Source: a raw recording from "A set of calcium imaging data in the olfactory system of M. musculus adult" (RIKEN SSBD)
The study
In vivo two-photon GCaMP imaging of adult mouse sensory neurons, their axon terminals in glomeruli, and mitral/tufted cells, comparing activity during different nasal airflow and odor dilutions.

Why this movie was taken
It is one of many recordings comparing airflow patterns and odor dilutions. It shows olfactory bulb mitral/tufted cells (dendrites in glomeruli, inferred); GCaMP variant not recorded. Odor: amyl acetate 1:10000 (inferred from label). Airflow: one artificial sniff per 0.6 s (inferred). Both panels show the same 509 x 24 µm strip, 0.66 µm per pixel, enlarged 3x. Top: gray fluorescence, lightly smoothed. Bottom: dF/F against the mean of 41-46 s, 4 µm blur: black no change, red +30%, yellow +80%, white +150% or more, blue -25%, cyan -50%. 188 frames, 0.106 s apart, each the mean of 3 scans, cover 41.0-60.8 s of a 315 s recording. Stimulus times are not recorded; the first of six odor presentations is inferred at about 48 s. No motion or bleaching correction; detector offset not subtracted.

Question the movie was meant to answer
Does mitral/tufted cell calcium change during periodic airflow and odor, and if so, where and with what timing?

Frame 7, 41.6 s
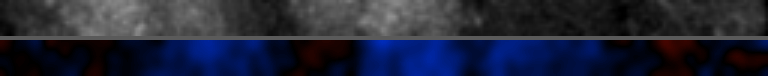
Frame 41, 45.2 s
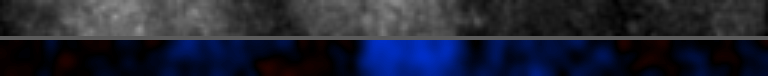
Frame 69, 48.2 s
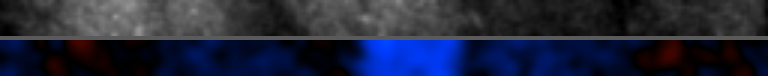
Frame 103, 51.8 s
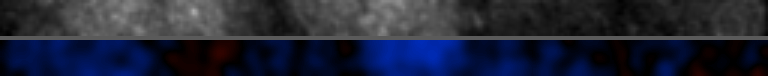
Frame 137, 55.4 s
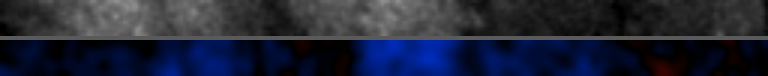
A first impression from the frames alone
Odor and airflow sensitivity are nearly opposite in two glomeruli of the same field. In the frames, the outer glomerulus barely follows the 0.6 s cycles before 48.8 s, then gives the largest signal of the movie (notes: at least +150% at 49.1 s). The mid-strip glomerulus has the strongest baseline rhythm, yet its largest odor-period peak is only about 42%. Other work shows that many sensory neurons respond to airflow as well as odor. If airflow drive were a uniform gain on all sensory neurons, the two rankings should agree. Inference: receptor identity may set mechanical and chemical sensitivity separately. Near-saturating airflow drive at mid-strip, or a low affinity there for amyl acetate, could also explain it.

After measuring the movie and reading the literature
Air-paced and odor-responsive glomeruli only partly overlap
In one strip of mouse olfactory bulb, the spot that answered the odor most was barely paced by plain air pulses and the most air-paced bright spot answered the odor less, but across six regions the two responses showed no consistent relation, and uneven airflow responses between spots are already described.

The tests that would settle the proposed cause could not be run: clean-air blanks, other doses, all six presentations and sensory axons of the same glomeruli are not available. The test of a general opposite ranking was run and came out against it. Of 15 pairs among six regions, 8 are ranked oppositely, and the rank correlation is 0.03.

The chosen pair is nevertheless real. The outer region varies by about 4.5% with each 0.6 s air pulse and rises by at least 220% with the inferred odor; the display clips there. Mid-strip varies by about 20% and peaks at 64%, not 42%. With the air rhythm subtracted, the odor peaks are 224% and 44%. The outer region is not silent to air: its small rhythm is steady and about 120 degrees from mid-strip's. Two regions with little response share a similar phase, so background light or focus change may contribute; sideways motion is too small.

The other regions show why the pair cannot be generalised. The outer region's neighbour follows both stimuli. A dim region is as strongly paced as mid-strip relative to its baseline, and its rhythm weakens during the odor. One region has a small odor response and almost no rhythm; one has little of either. This fits no consistent relation, but six regions in one field cannot prove independence.

The continuous-airflow movie shows the same field. The 0.6 s rhythm is gone, and the odor order is kept: at least 247% outer, 58% neighbour, 34% mid-strip. This argues against saturation by pulsed air, though steady air could also drive mid-strip. Two results limit it: mid-strip's odor peak there only equals a spontaneous event before the odor (33%), and the outer undershoot after the odor is absent.

Processing is an unlikely source of the main contrast. Averaging three scans scales the rhythm by 0.95 everywhere, offset subtraction keeps the order, and measured motion predicts at most 0.5% in these two regions. The excerpt, however, holds one of six presentations.

Ordinary odor tuning combined with uneven airflow drive is the simplest account. Whether receptors, sensory neurons or bulb circuits produce the difference is untested; that the cells are mitral and tufted is itself inferred. The likely source, Iwata 2017, was not readable. The nearest paper opened, PMC13116878, reports from earlier work that airflow responses differ between glomeruli and suggest receptor-specific mechanosensitivity. PMC3610170 describes sniff-locked activity in glomeruli not responding to an odor. What remains new is a six-region example in one field.

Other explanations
These are not all exclusive. 1. Receptor identity sets mechanical and chemical sensitivity separately: consistent, untested here; about 30% as main cause of the airflow difference. 2. Circuit shaping makes A's net airflow response small: the shifted phase fits, and A's post-odor undershoot (-16% mean, frames 87-104) fits; against, the undershoot is absent under continuous airflow (+1%), and unresponsive C and F share a similar phase, so the phase may be background or focus change; about 30%. 3. Airflow nearly saturates D: D rises from a pre-odor maximum of +28% to +64%, unclipped, and its odor peak is not larger without pulses (+34%); but tonic drive by continuous flow is possible, so weakened, not excluded; about 10%. 4. D has low affinity for amyl acetate: simple, fits, part of the best explanation; no other dose available. 5. A general inverse rule between the two sensitivities: not supported, about 5%. 6. Display, averaging or motion produced the A/D contrast: about 3%. In-plane motion of the measured size predicts at most 0.3% in A and 0.5% in D; three-scan averaging scales the rhythm by 0.95 in all regions; subtracting up to 90% of the darkest level changes no ordering of A and D. Focus change along depth was not testable.

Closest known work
Nearest opened: PMC13116878 (discussion read). Same: airflow responses unequal between glomeruli, and receptor-specific mechanosensitivity already suggested. Different: its own data are slow basal maps in awake mice, and passages read do not rank airflow against odor strength. Left as new here: only a six-region example pairing the two in one field. PMC3610170 (passages read): sniff-locked mitral/tufted signals occur in glomeruli that do not respond to the odor and are subtracted; very close to the dissociation, but treats sniff locking as shared. PMC7378796 (passages read): sniff locking of sensory input and projection neurons. PMC6597857 (passages read): clean-air inhalation excites 22 of 231 superficial tufted cells and suppresses 21 of 231. PMC8691435 (passages read): honey bee, broad air and sparse odor patterns. PMC3027679 (listing only): nasal flow rate reshapes rat bulb odor response. PMC4299258 and PMC2227320 not available.

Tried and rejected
General inverse ranking: 8 of 15 pairs, rho 0.03. Ceiling at mid-strip: weakened only. Motion: an integer-shift estimate flagged 40 of 188 frames; a gain-free subpixel fit that recovers a 1 px control gives SD 0.11-0.13 px in A and D, with a rhythm of 0.11 px in A above its null, too small by prediction. One script failed. Light spread from A into B: B peaks at frame 83, after A's maximum at frame 77, with a plateau across B. Detector offset: no change in order. Literature searches found no airflow-versus-odor amplitude comparison in mouse glomeruli; the likely source is unread.

